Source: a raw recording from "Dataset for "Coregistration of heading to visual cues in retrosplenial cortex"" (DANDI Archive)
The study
The authors image calcium activity in the posterior dysgranular retrosplenial cortex of awake, head-fixed mice inside a round, air-floated chamber with visual cues on its wall. They ask how this cortex aligns the sense of heading with visual landmarks. Heading changes when a motor or the mouse turns the chamber, or when the mouse itself is turned.

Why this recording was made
It is one of many, not chosen for what it shows. Here female mouse SKKS112 is slowly turned by its head plate inside a still chamber (first rotation block, lit according to the protocol). Excitatory neurons express GCaMP6s (Slc17a7-Cre transgenic), which brightens when calcium rises with firing. One two-photon fluorescence panel; 1.63 µm per pixel, about 780 µm across; 150 frames, 0 to 59.6 s, about 0.4 s apart, each averaging 4 raw frames. Heading stays at 0° until about 4.5 s, then increases by roughly 12° per second; a full turn ends at 35.2 s and the last listed heading is 278° at 58.5 s. Cue positions were not recorded. Frames are digitally turned back and shifted to hold cells in place, so edges and shading rotate and focus can vary with angle. Smoothing is 0.7 px, contrast is fixed, and bleaching is not corrected.

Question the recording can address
Does the fluorescence of individual neurons change with the mouse's heading during rotation, and if so, in which cells and when?

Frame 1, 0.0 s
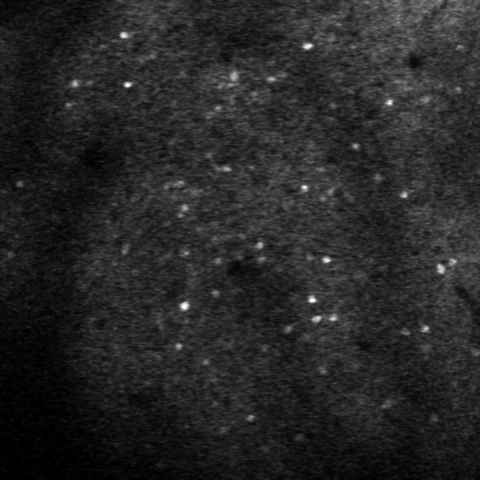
Excitatory neurons of the posterior dysgranular retrosplenial cortex are shown here while the mouse is still at heading 0°, about 4.5 s before rotation begins. This cortex receives visual input and is linked to the head-direction system of the anterior thalamus and postsubiculum. In other work, some of its neurons fire only over a limited range of headings, and vestibular signals can update that heading estimate while landmarks anchor it. Passive rotation inside a still, lit chamber changes both vestibular input and the visual scene, so this block alone cannot separate their contributions.

Firing opens voltage-gated calcium channels, and GCaMP6s reports the resulting calcium over hundreds of milliseconds to seconds, so its signal trails the spikes and outlasts them.

At rest, a few dozen scattered somata, roughly 10–15 µm wide, stand out from a dim neuropil of dendrites and axons. One soma in the close-up extends a short process, probably a dendrite, and dark gaps probably mark blood vessels. Most of the population is presumably near baseline calcium and hard to see. The brightest cells may be firing now, or may simply hold more indicator or calcium; a single frame cannot tell, and none can yet be called heading-tuned.

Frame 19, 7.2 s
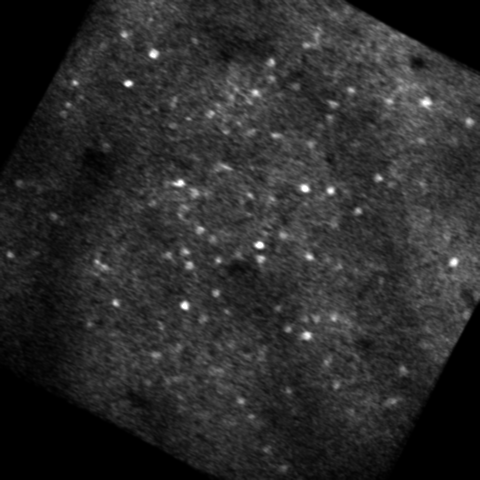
As passive rotation carries the mouse from 0° to about 28°, the visible set of neurons changes quickly, and the imaged plane has probably begun to move, so firing and focus are mixed from here on. The coarse pattern of vessels and neuropil, which depends little on spiking, is steady at fixed heading and starts to drift once turning begins; vessels serve elsewhere as an activity-independent marker of axial shifts (PMC7318612). By 7.2 s just over half of the bright somata are new, against about one in seven over the same time in a recording of this mouse with only the chamber turned.

In the close-up, one soma near the dark, vessel-like gap strengthens around rotation onset and is strong by 6.0 s; another, just below the initially bright trio, follows by 7.2 s as the trio fades. New spike bursts and calcium clearance would do this, but so would a plane crossing cells at different depths, which brightens some and hides their neighbours.

The better evidence for firing comes before turning. One soma brightens about 1.5-fold within 0.8 s at a fixed heading and stays bright for some 4 s, as continued spiking would produce, and heading cannot have caused it. Its fading after 4.8 s coincides with the plane change and cannot be read as silence.

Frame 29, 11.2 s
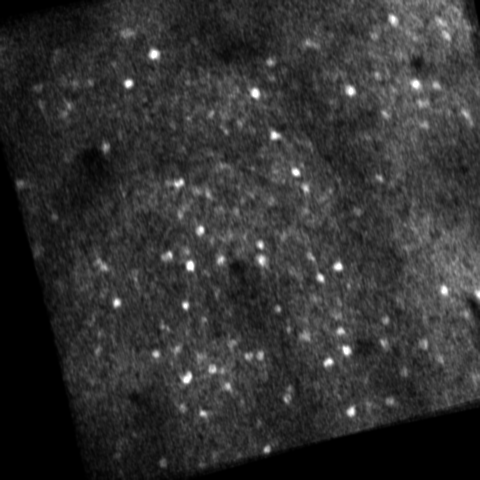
The imaged plane probably keeps sliding through the tissue as the mouse is carried from about 30° to 80°, so the neurons that appear in turn are not good evidence of successive firing. The vessel and neuropil pattern goes on drifting, and about 40% of the somata bright at 11.2 s were dark at 7.2 s, roughly three times the turnover in this mouse when only the chamber turned.

In the close-up, one soma switches on between 8.0 and 8.4 s (near 45°) and stays bright to 11.2 s, with a neighbour strong by 9.2 s. Farther down, one soma brightens at 8.4 s, and another climbs smoothly from 8.4 s to a plateau at 9.6 s that it keeps. The soma just above them that led at 7.2 s fades from 8.4 s, and another pair in mid-field also dims. A rise over about a second to a steady plateau could be sustained spiking, or a soma entering the focal plane and remaining in it.

Neurons preferring different headings would also light up in sequence, as would cells following passing visual features or time since rotation onset. On a first pass with a moving plane, none of these can be told apart.

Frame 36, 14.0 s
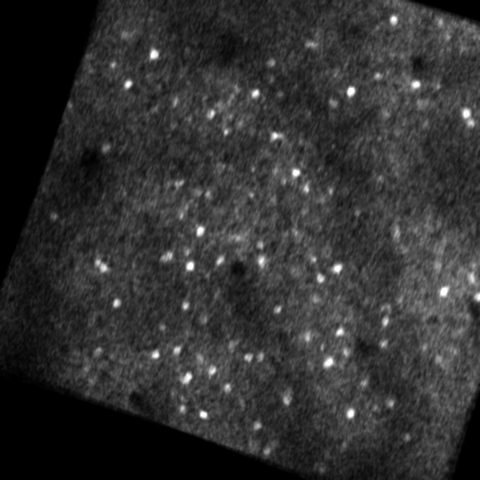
Most neurons stay loaded with calcium as heading goes from about 80° to 110°: 82 of 87 bright somata are still visible at the end. With the vessel pattern as alike at start and finish as in a recording of this mouse with still tissue, single-cell changes here are somewhat more trustworthy.

In the close-up, one soma, already lit near 10 s, is at full brightness by 11.6 s and holds to 13.6 s. The soma just below it is full until 12.0 s, then falls to less than half by 13.2 s. Sustained spiking in the first and calcium clearance in the second would fit. Elsewhere, a pair near the field's edge strengthens by 13.2 s, a mid-field soma fades after 12.0 s, and a soma near the opposite edge becomes bright at 14.0 s.

Focus still contributes. At 12.8 s many cells change together as a thin process, probably a dendrite, appears between two somata. At 14.0 s the process vanishes and the field again resembles that at 12.4 s, so the plane probably moved and came back. The soma that dimmed recovers only part of its brightness at that moment, which suggests that some of its loss is real calcium clearance and some is focus. Heading and elapsed time remain confounded until the second turn.

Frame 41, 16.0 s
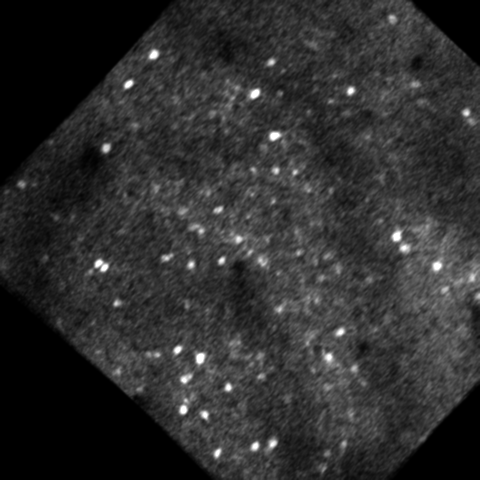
The imaged plane probably moves again as the mouse is carried from about 110° to 135°, and this explains much of the apparent passing of activity between neurons. Nearly three in ten of the somata bright at 14.0 s are lost by 16.0 s, where this mouse loses about one in six when only the chamber turns, and the vessel pattern drifts with them.

The step from 14.0 to 14.4 s is clearly focal. The close-up pair and several lower cells jump together while others drop, and the thin process between two somata is visible again. The field from 14.4 s matches that at 12.8–13.6 s, so the earlier apparent recovery at 14.0 s was a brief return to the previous plane.

Some later changes may still be firing. In the cluster near the lower edge, one soma strengthens steadily from 14.4 to 16.0 s while a soma beside it fades. Across the field, two adjoining cells become strong between 15.2 and 16.0 s as a soma just below them dims. Calcium entry in some cells and clearance in others would produce such opposites, but so would a plane leaving one soma for its neighbour. Only the second turn can test heading preference.

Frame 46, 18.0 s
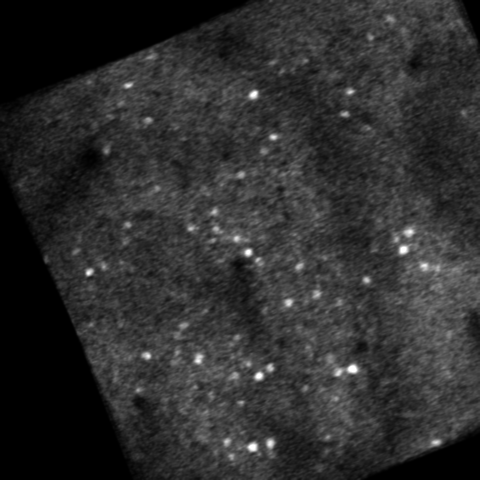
Most of the turnover as heading advances from about 135° to 160° is probably the imaged plane moving, with firing hard to separate from it. Fewer than half of the somata bright at 16.0 s are still visible at 18.0 s, although over the same time this mouse keeps about nine in ten when only the chamber turns. The vessel pattern shifts as well, so the network has probably not fallen silent.

Near the lower edge, several bright somata are nearly gone by 16.8 s, faster than GCaMP6s usually decays. At 18.0 s, scattered somata appear together while others dim and one large soma seems to split in two, a second focal step.

Within this, beside the dark, vessel-like spot in the close-up, a soma climbs over about a second to full brightness at 16.4 s and holds through 18.0 s, while two nearby somata that were bright fade by 16.8 s. In the adjoining pair farther up, one cell weakens as its partner strengthens. Another soma, at the end of the elongated dark gap, brightens more gradually from 16.8 s. Sustained spiking would keep calcium high in these cells, but a soma that enters the plane and stays in it looks the same, so they are only candidates for the second pass.

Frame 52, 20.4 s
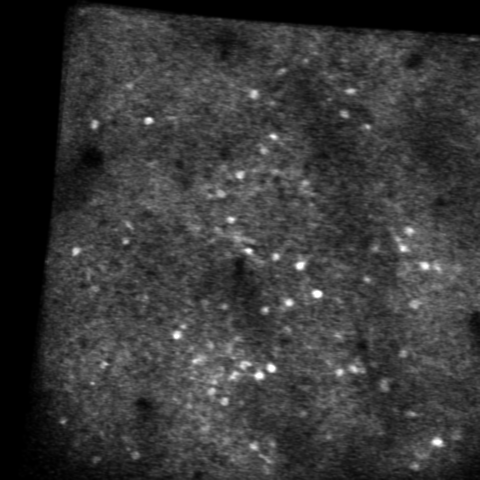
Most of the active set persists as the mouse is carried from about 160° to 180°, with only a few gradual changes in firing. In the close-up, two adjoining somata trade places: the upper one leads until 18.8 s, then the lower strengthens from 19.2 s and is clearly brighter by 20.4 s. Across the field, a soma beside the bright pair rises by 19.2 s and stays strong. Both fit new spiking that keeps calcium elevated. The soma next to the dark, vessel-like spot, bright since 16.4 s, holds until 20.0 s, so its response spans roughly 40° of heading or is simply long-lasting.

The abrupt turnover at 20.4 s is probably mainly a plane change. Several somata near the lower and side edges vanish within 0.4 s, faster than GCaMP6s normally decays, while others appear together and thin processes emerge beside somata. Some newcomers may also be firing, but their onsets cannot be assigned to a heading near 185° yet.

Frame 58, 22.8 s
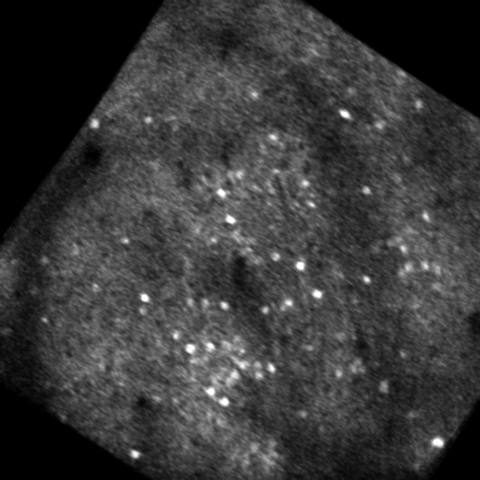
Most neurons stay loaded with calcium as heading advances from about 185° to 215°, with 61 of 71 bright somata still visible at the end, and the main turnovers follow plane shifts rather than obvious bursts. Two adjoining somata at the lower edge of the dense cluster rise between 20.0 and 20.8 s and stay near the same level to 22.8 s. Repeated spiking could hold them there, but they come on with the plane change already flagged at 20.4 s, so their onset does not mark a preferred heading.

Between 21.6 and 22.0 s, many cells change at once. In the close-up, one soma drops and stays dim while its neighbour, under 100 µm away, stays bright. Across the field, one soma brightens sharply as the cell just above it fades, and two more become prominent in the dense cluster. Such synchrony, including losses faster than GCaMP6s usually decays, points to another plane change; opposite changes between neighbours are what cells at different depths would show.

Several somata remain bright throughout, so they show no clear preference within this arc. The step near 200° needs to recur in the same cells, at the same plane, before it could count as tuning.

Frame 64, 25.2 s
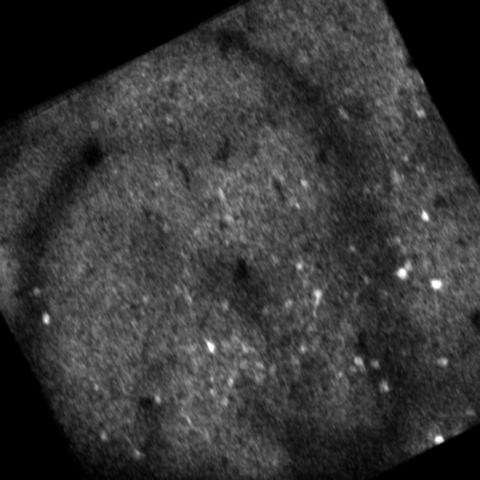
The imaged plane probably leaves many neurons as heading advances from about 215° to 243°, so the apparent silencing is not good evidence that the network stops firing. Most somata hold until 23.6 s, then dim across the field from 24.0 to 25.2 s, when only half of those bright at 22.8 s remain. A thin process appears beside a soma near the round, vessel-like gap at 24.0 s, and by 25.2 s one remaining cell has a process leading away. If such processes are apical dendrites leaving their somata, the plane has moved shallower, but the frames do not show direction. The slight stretching of other cells runs along the scan lines, so it says nothing about their shape.

Some firing changes may survive this. In the dense cluster, one soma fades by 24.0 s while its close neighbour stays bright through 25.2 s. Across the field, one soma strengthens by 24.8 s and another nearby is very bright by 25.2 s. Spiking would explain these gains against the general loss, but a tilted plane could also bring such cells into focus, so neither can yet be assigned a preferred heading.

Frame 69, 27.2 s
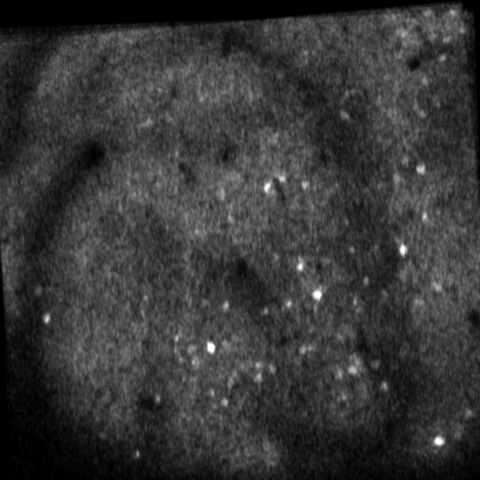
The imaged plane probably keeps moving through deeper or shallower tissue as heading advances from about 243° to 266°, rather than returning to the cells it left. Of 37 somata lost between 22.8 and 25.2 s that stay in the field, only 4 are bright again at 27.2 s, and the number of bright cells stays near 40, about half that at 24.0 s.

Locally, processes do give way to cell bodies. The soma with a process leading away keeps that process through 26.4 s, then becomes compact and bright by 27.2 s. Beside a small dark slit, thin processes at 26.0–26.4 s give way to two bright somata. Conversion of a neurite into a soma within a second is a change of plane, not of firing, and it strengthens the view that the dimming near 24–25 s was focal.

Across the field, two somata bright at 25.2 s fade, mostly after 26.4 s, as one about 40 µm from the nearer of them strengthens from 26.4 to 27.2 s. Another brightens by 25.6–26.0 s and persists. Calcium clearance and entry could explain this, but a tilted, moving plane explains it equally well. The close-up holds no clearly active soma; its change is mainly tissue entering the field.

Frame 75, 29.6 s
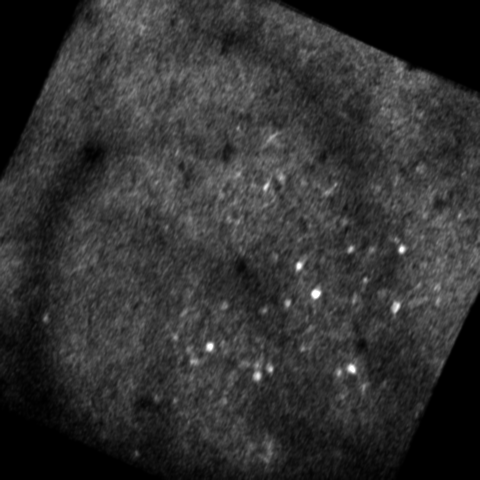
One neuron appears to fire a burst as heading advances from about 266° to 295°, while most of the bright set, 33 of 38 somata, persists. A soma far from the close-up, not evident through 28.8 s, is faint at 29.2 s and bright at 29.6 s, near 290–295°. Its neighbours and the vessel pattern hold steady, so fast calcium entry after a spike burst explains it better than a plane change, though later frames must confirm it.

In the close-up, a soma in the lower cluster becomes compact and bright by 27.6 s and, despite a dip at 28.0 s, stays strong to 29.6 s, while the two brightest neighbours hold steady. Near the opposite edge, another soma fades gradually, consistent with calcium clearance after firing slows, though edge shading may contribute. The very bright soma at the lower corner simply leaves the imaged field.

At 29.6 s, some mid-field somata give way to aligned, elongated profiles. Their common direction is mostly that of the scan lines, so image blur probably causes the alignment, even if one or two are real dendrites; the losses there do not establish silencing.

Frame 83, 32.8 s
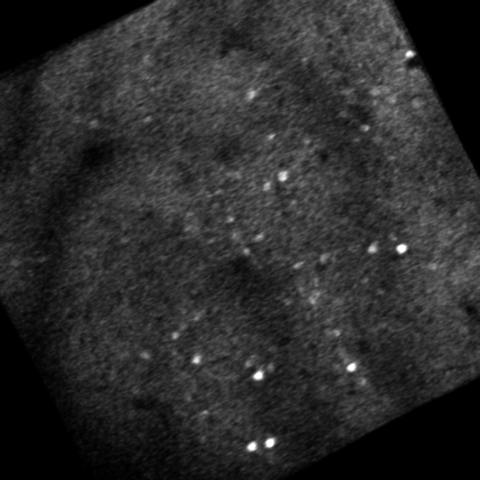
Plane change and firing are both probably altering the active set as heading advances from about 295° to 330°. Between 31.2 and 31.6 s (near 315°), fine, branched processes at the lower edge give way to two compact, bright somata, while the mid-field's brightest soma breaks up into faint, process-like profiles by 32.4 s. These opposite conversions suggest that the plane tilts through the tissue. Distant cells changing in opposite directions are therefore weaker evidence for firing than earlier notes implied.

Some close-up cells are better candidates for spiking. One soma brightens at 31.2 s, before most of that step, peaks near 31.6 s and persists to 32.8 s. A second gains calcium by 31.6 s and holds, while a cell about 50 µm away stays bright throughout. Farther out, two somata appear together at 30.8 s; the lower fades by 31.6 s as the upper persists, then weakens. Staggered bursts and calcium clearance would fit, but heading preference still needs the second turn.

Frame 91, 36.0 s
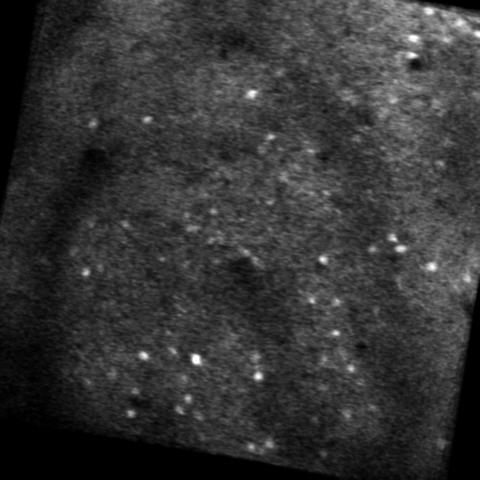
The imaged plane probably shifts again as the mouse finishes its first turn, passing from about 330° through 360° to roughly 10°, and this accounts for much of the apparent handover. More than half of the somata bright at 36.0 s are new, against about one in eight over the same time when only the chamber turned around this mouse.

The clearest step is at 34.4–34.8 s. A bright soma in the lower field drops sharply, others strengthen together, and a nearby soma is replaced by a stretched, process-like profile. In the close-up, one of two bright somata weakens by 34.8 s while a third, just above and between them, is faint at 34.4 s and clear by 36.0 s, by which time the brightest member has also dimmed. Calcium clearance and entry within about 50 µm could do this, but the timing matches the plane step. The once-bright mid-field soma is nearly lost by 34.8 s, and the pair at the lower edge fades from then to 36.0 s, perhaps by calcium clearance, though edge shading may contribute.

Headings now begin to recur, allowing the first test of tuning. That test needs the same cells to be in the plane at the same heading on both turns.

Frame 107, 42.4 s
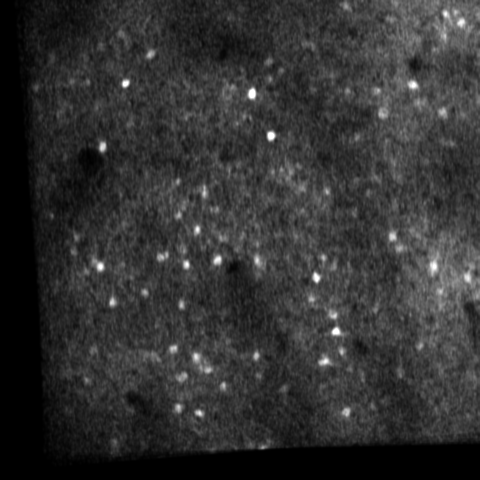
The imaged plane probably moves back toward tissue seen earlier in the first turn as the second pass carries the mouse from about 10° to 85°. By 42.4 s the vessel and neuropil pattern most resembles that at 12–14 s. About half of the somata bright at 36.0 s have gone, while many mid-field somata appear together.

Some changes may be firing. Two distant somata, faint at 36.0 s, are bright by 37.2 s (near 25°) and weaken over the next 2–3 s, a time course that fits a spike burst followed by calcium clearance.

The upper mid-field gives the first same-cell comparison. A soma there strengthens by 39.2 s (near 47°) and stays strong to 42.4 s, with a neighbour about 75 µm away bright throughout. On the first turn this same soma also reached full brightness near 45°, but it then stayed bright past 200°, as did its neighbour. A matching onset would fit a shared heading preference, whereas the long first-turn response argues against a narrow one, and a returning plane would reveal both cells together anyway.

By 42.4 s, the leading close-up soma is nearly lost as one about 30 µm below it becomes bright and the upper pair dims. Thin processes beside somata at 40.4–41.2 s suggest that the plane was already shifting.

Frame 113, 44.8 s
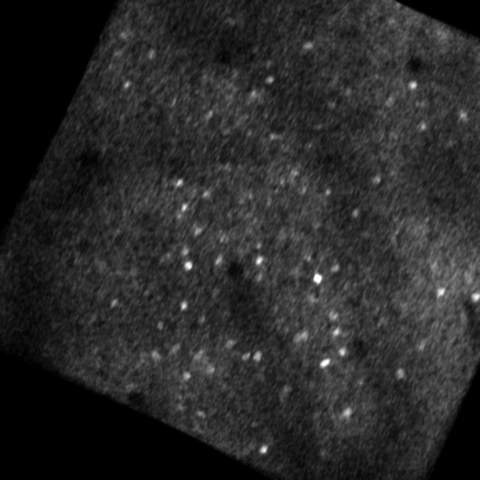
A moving plane, with some firing, probably reshapes the active set as the second pass goes from about 85° to 115°. The upper mid-field soma that came on near 47° and its neighbour stay bright to 44.0 s, then nearly vanish together by 44.8 s. That is faster than GCaMP6s usually decays, and many cells on that side dim too, so they probably left the plane. On the first turn the same two somata stayed bright through these headings, which also rules out heading as a sufficient cause of their loss.

The clearest handover suggesting firing is at the far side: one soma fades over about 1.5 s while another, roughly 45 µm away, gains calcium from 43.6 s and dominates by 44.4 s. In the close-up, one soma strengthens by 43.6 s (near 100°) and holds, and another in mid-field brightens steadily to 44.4 s. Renewed spiking would produce these gains, though a tilting plane could as well.

Here the second pass briefly shows roughly the tissue seen at similar headings on the first turn, around 12–14 s, and many of the same somata are bright. Since plane and heading now coincide, this overlap cannot show which of the two the cells follow.

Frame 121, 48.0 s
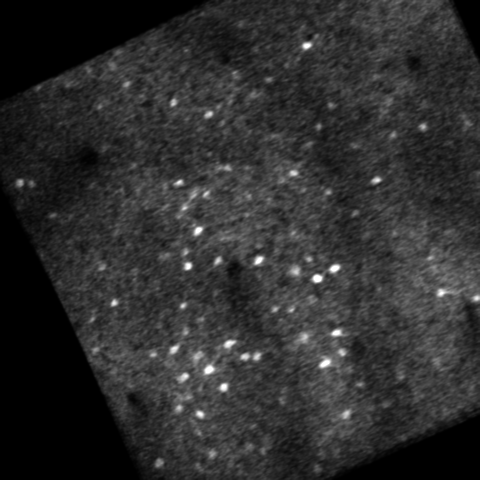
Several neurons in the dense cluster probably begin firing in turn as the second pass goes from about 115° to 153°. One soma there becomes strong by 46.8 s (near 138°). A neighbour about 40 µm away is faint then and bright by 47.6 s, and both hold to 48.0 s. Higher up, one soma gains calcium from 46.4 s and persists. Meanwhile, a close-up soma bright since 44.8 s fades slowly after 46.4 s, as calcium clearance would produce. A far-side soma also fades over about 2 s while another brightens and holds.

At 46.4 s the plane probably shifts briefly: several cluster somata and one very bright soma dim together and recover by 46.8 s, while another brightens only for that moment. The cluster's rise outlasts this, but a slower tilt could still contribute.

Most of the cluster cells now bright, 9 of 10, were also bright near 110–135° on the first turn, so these are largely the same neurons. They are not selective for that arc: several were already bright near 85° on the first turn and near 65–80° on this one, and dim in between at 110–125°. Reappearance of the cluster with its plane explains this better than tuning.

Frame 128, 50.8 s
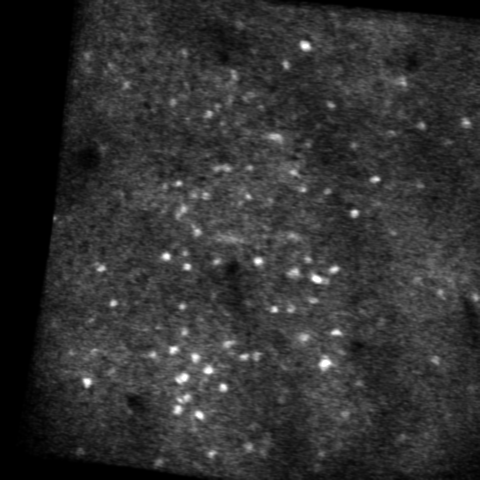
Firing probably changes in a few neurons as the second pass goes from about 153° to 187°, while 70 of 73 bright somata persist. In the close-up, an upper soma is only a faint smear at 48.4 s, but gains calcium from 49.6 to 50.0 s (near 175°) and is compact and bright by 50.8 s while its neighbour holds. Across the field, another soma strengthens over the last second as one on the far side, strong to 48.8 s, fades by 50.4 s, as calcium clearance would produce. With most surrounding cells steady, spiking is a fair explanation for these isolated changes.

The 48.4 s step (near 157°) is less secure: several somata in the dense cluster, and one far above it, brighten together within 0.4 s, so a small plane change probably contributes.

The bright set here has little in common with that seen at the same headings on the first turn, when the plane was elsewhere. This mismatch therefore neither supports nor excludes tuning, and it argues that the plane is not fixed by angle. The stretched profile in mid-field at 50.8 s lies along the scan lines and need not be a dendrite. The soma by the lower edge simply enters the imaged field.

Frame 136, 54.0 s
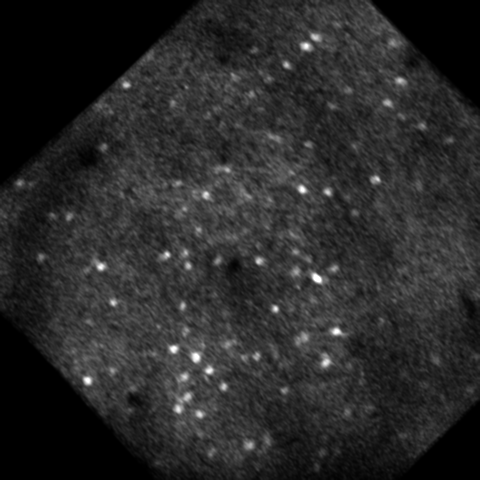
Some neurons hand over activity as the second pass goes from about 187° to 225°, while the imaged plane probably shifts again. In the dense cluster, one soma stays very bright to 52.4 s, then fades over about 1.5 s, as calcium clearance would produce, while a neighbour about 40 µm away strengthens and leads by 53.6 s. On the other side of mid-field, one soma gains calcium by 52.0 s and later weakens as another, also about 40 µm away, becomes bright by 53.6 s. In the close-up, the soma beside the round, vessel-like gap and one higher up brighten by 53.6 s, probably from new bursts; those along its outer edge mostly just enter the field.

Several cells come on together by 52.0 s (near 200°), which points to a local plane tilt or shared drive. The first turn also had a step near 200°, but it occurred in a different set of cells: the two bright sets at this heading are essentially unrelated. Neither heading tuning nor a focus shift locked to angle is therefore supported by that coincidence. By 54.0 s, several somata are lost and others look thin or stretched, so part of the late dimming is probably focal.

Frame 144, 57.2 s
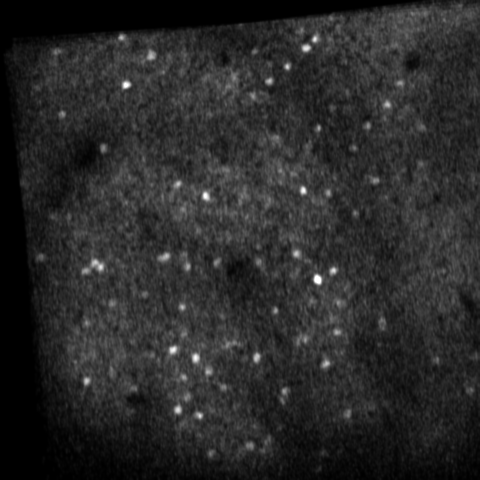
A few neurons probably change their firing while many of the brightest stay loaded with calcium as the second pass goes from about 225° to 263°. In mid-field, one soma is weak at 54.0 s, brightens by 56.0 s (near 248°) and holds, close to a cell that stays very bright throughout. A soma below them, strong to 55.2 s, dims by 56.0 s, as calcium clearance would produce. Near the lower edge, another brightens at 54.4 s and fades after 55.6 s, resembling a short burst, though edge shading may contribute.

In the close-up, one soma strengthens by 56.0 s, but a thin process appears beside it at 56.8 s, so focus may contribute. Much of the rest is tissue entering the field.

The first turn's widespread dimming near 228–243° does not clearly recur, which argues that focus is not strictly locked to angle. The process near 258° does recall that turn, so tuning remains unresolved.

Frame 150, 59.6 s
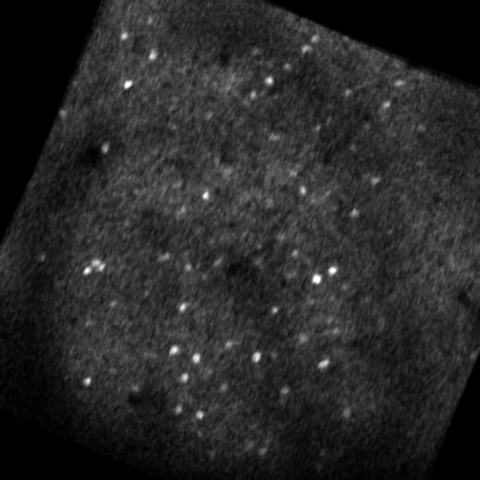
Most bright neurons keep their calcium as the second pass goes from about 263° to 278° and, with rotation still visible, on to an extrapolated 290°: 51 of 55 remain visible and almost none is new. Single cells still change. In mid-field, a soma about 30 µm from the very bright, persistent cell gains calcium, becoming clearly stronger by 59.2 s. In the dense cluster, one soma becomes compact and bright by 58.8 s as another about 50 µm away dims, which fits new spiking beside calcium clearance. Near the upper edge, a pair fades from 58.4 s while a soma about 80 µm away strengthens, though edge shading may dim the pair.

At 58.4 s several cluster cells dim together and partly recover by 58.8 s, probably a brief plane shift or smear. The slight elongation of cells by 59.6 s lies near the scan direction and is not evidence of dendrites.

The very bright cell has now stayed bright through more than 200° of heading, so it is not narrowly tuned. The recording supports changing activity in a few individual neurons, but heading tuning remains unproven: the second turn is incomplete, and the plane differs between the turns at most shared headings.

